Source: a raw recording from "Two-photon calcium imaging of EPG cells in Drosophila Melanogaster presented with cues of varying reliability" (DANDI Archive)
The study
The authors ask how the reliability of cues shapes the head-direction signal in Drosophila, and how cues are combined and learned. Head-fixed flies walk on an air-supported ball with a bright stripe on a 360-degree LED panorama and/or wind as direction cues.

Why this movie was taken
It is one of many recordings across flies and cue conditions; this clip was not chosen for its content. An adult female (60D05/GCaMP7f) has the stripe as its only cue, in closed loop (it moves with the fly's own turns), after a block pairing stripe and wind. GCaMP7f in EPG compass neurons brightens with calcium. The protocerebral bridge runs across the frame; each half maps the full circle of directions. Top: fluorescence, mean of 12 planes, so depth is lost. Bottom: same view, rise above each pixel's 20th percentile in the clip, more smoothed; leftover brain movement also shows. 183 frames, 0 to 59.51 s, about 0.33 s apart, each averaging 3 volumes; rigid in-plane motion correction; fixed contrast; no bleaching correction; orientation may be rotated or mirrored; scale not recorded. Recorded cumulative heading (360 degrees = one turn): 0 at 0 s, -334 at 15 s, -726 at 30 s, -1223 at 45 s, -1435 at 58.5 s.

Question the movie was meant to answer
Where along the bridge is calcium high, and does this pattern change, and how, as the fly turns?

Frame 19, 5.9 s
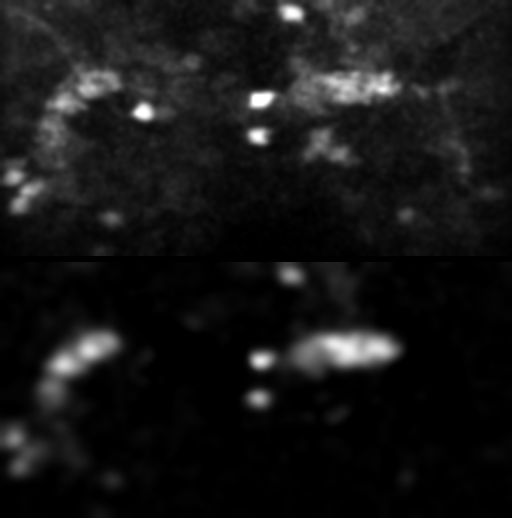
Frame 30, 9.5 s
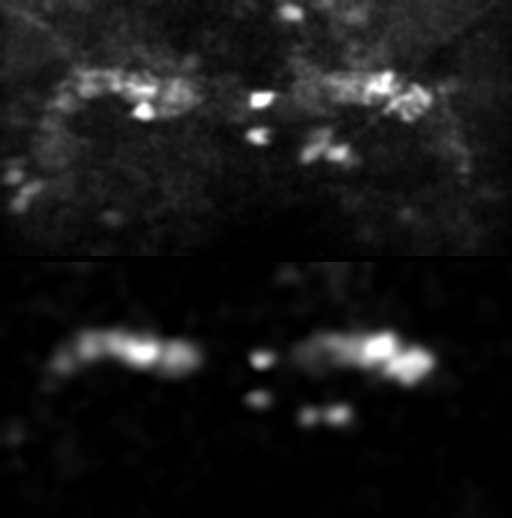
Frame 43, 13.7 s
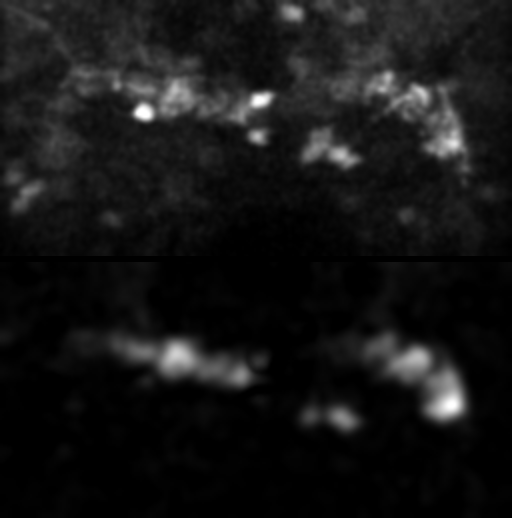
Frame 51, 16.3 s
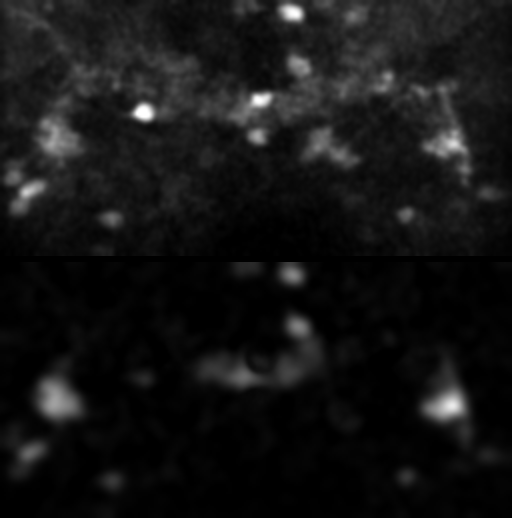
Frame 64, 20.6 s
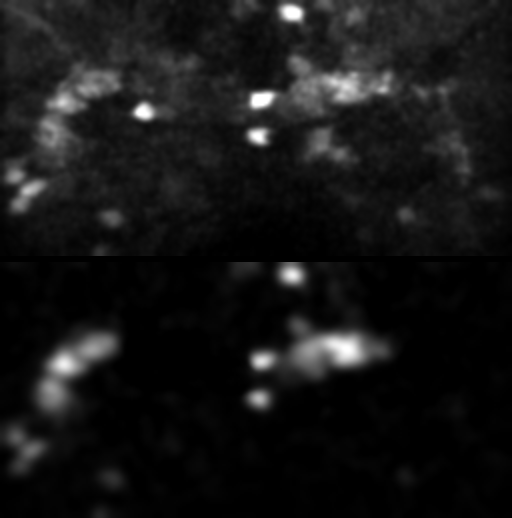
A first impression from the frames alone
On all four laps the EPG bump leaves the seam at nearly the same heading, although it arrives at different headings. Seen: trailing activity collapses and both copies move off near 4.3, 19.6, 34.7 and 45.4 s, when heading is about 140-170 degrees past a whole turn. On laps 2 and 3 the bump waits about 3 and 2.5 s while the fly turns about 115 degrees. On lap 4 it arrives about two glomeruli late, stays briefly and leaves at the same phase. Known: plastic inhibitory ring-neuron input ties the bump to visual cues. Inference: stripe position releases the bump. A sticky network with a fixed dwell time would have released the late lap later. The stripe may also be poorly seen, for example behind the fly, during the stall, with the catch-up beginning when it returns to view; absolute stripe position was not given.

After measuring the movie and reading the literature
Fly compass leaves one spot at similar headings
On four turns in one fly, the brain's compass signal left the ends of its map at nearly the same direction of travel although it got there at different ones; whether the visual stripe released it was not tested, and a similar but shorter halt appeared with wind as the only cue.

What is missing comes first. Stripe azimuth is not given, there is no darkness or shifted-stripe clip, and no other stripe movie contains full turns, so release of the bump by the stripe is untested. The nearest test available, the same fly with wind only, came out partly against it: the bump halted at the seam on one of two forward crossings (about 70 degrees of turning, 10 of bump).

The observation itself holds. The fly turns about four times in one direction and two copies of the EPG bump sweep along the bridge halves in agreement. On 4 of 4 laps the trailing end goes dark at 163, 140, 168 and 145 degrees past a whole turn, each known only to a bracket of 20-56 degrees. Arrivals spread far more, SD 61 against 12.8, though one late lap contributes much of that. At the phases named, surrogate drift gives a ratio this large 1.2% of the time; allowed to search all phases, 11%. The named phases came from this clip, so the smaller value is generous.

On laps 2 and 3 the bump stays put through about 100 degrees of turning, then outruns heading. Laps 1 and 4 do not stall overall. The seam is not the only place where the bump fails: on lap 3 it stops and runs backwards from mid-bridge between 36 and 41 s, while its vector strength is low. By first crossing, bump phases 45-225 line up across laps; by last crossing only a narrower stretch after the seam does.

A fixed dwell is ruled out, since dwell runs from about 1 s to over 6 s. The favoured account is ordinary: an imperfectly anchored compass drifts and is corrected more strongly at some headings. Chance over four laps, a sticky seam, and distortion at the bridge ends remain open. Distortion is probably part of it: gain at the seam is low with stripe and with wind, and projecting 12 planes can stack end glomeruli. It does not by itself explain why the same crossing costs 41 degrees of turning once and 167 another time.

The source paper measures overall offset variance and learned visual weights; the passages read do not plot offset against heading within turns. Sticking at low turning speed is known from models, and drift with cue anchoring is established. What is left is a heading dependence in one fly over four laps. Plotting offset against stripe azimuth across all raw blocks of this fly would settle it.

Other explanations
1. Chance drift aligned over four laps: about 0.25. For: p = 0.11 in searched tests; phases chosen after seeing the data. Against: p = 0.012-0.033 at the named phases; offset explained by heading p = 0.035.
2. Sticky seam in the network, with or without cue release: about 0.2. For: seam halts on 2 of 4 stripe laps and 1 of 2 wind crossings; models and flies show sticking at low turning speed (PMC5440168 model, PMC9286743), and 37-43 deg/s in the stripe stalls lies in the reported range below 30-60. Against: lap 4 and the second wind crossing pass; the fly turned faster in the stalls than its clip average of about 25 deg/s; dwell is not fixed.
3. End-of-bridge coordinate distortion: about 0.1 as main cause, a likely contributor. For: low gain at the seam with both cues (0.71 wind, 0.64 stripe, phase 0-45); seam step about twice an average one. Against: sweep from phase 330 to 60 varies from 41 to about 167 deg; rescaling leaves the stalls (+24, +52).
4. Missing panorama panel (30 deg, top row, fly's right): about 0.05 alone; too narrow for stalls near 100 deg.

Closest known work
Nearest opened: PMC12321575 (passages): same recordings, offset variance and learned visual weights. Left as new: only that offset depends on heading within turns, in one fly.
PMC5440168 (passages): bump follows heading with drift in darkness; its model fails to move on slow turns, which its authors did not see in imaging.
PMC9286743 (passages): model bump does not move below 30-60 deg/s, said to resemble flies in Seelig and Jayaraman 2015 (not opened). Same stall, set by speed.
PMC12724720 (passages): bump-cue offset consistent with a bar, variable in darkness; no per-heading analysis in the passages.
PMC11446847 (passages): ER4d population covers the whole visual field, against a wide blind sector.
PMC10060160 (abstract only): rodent drift and re-anchoring.

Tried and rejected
Corrected from my first draft: I had said the wind clip crosses the seam without stalling; those windows were placed around the exits, and a matched search finds a halt on 1 of 2 crossings. I had also called every crossing from phase 45 to 225 tight; that holds for first crossings only.

Rejected: fixed dwell time (about 1 s to over 6 s). Simple constant lag: coherence rises only from 0.77 to 0.80 at 5 frames. Loss of signal: mean peak raw signal is 662-709 at headings 0-135 and lowest, 613, at 135-180, the exit headings, so no collapse in the stall. Low turning speed is not favoured but not excluded. Arc rescaling does not remove the stalls.

Could the processing produce it? Mean projection of 12 planes can stack folded end glomeruli and hide small bump movement at the seam, a real contributor; it cannot make exits tight and arrivals loose on its own. Averaging 3 volumes (0.33 s) is short beside stalls of 2-3 s. Heading given every 1.5 s limits each exit to a 20-56 deg bracket. The clip was picked as the most turning of three random stretches, which favours laps.

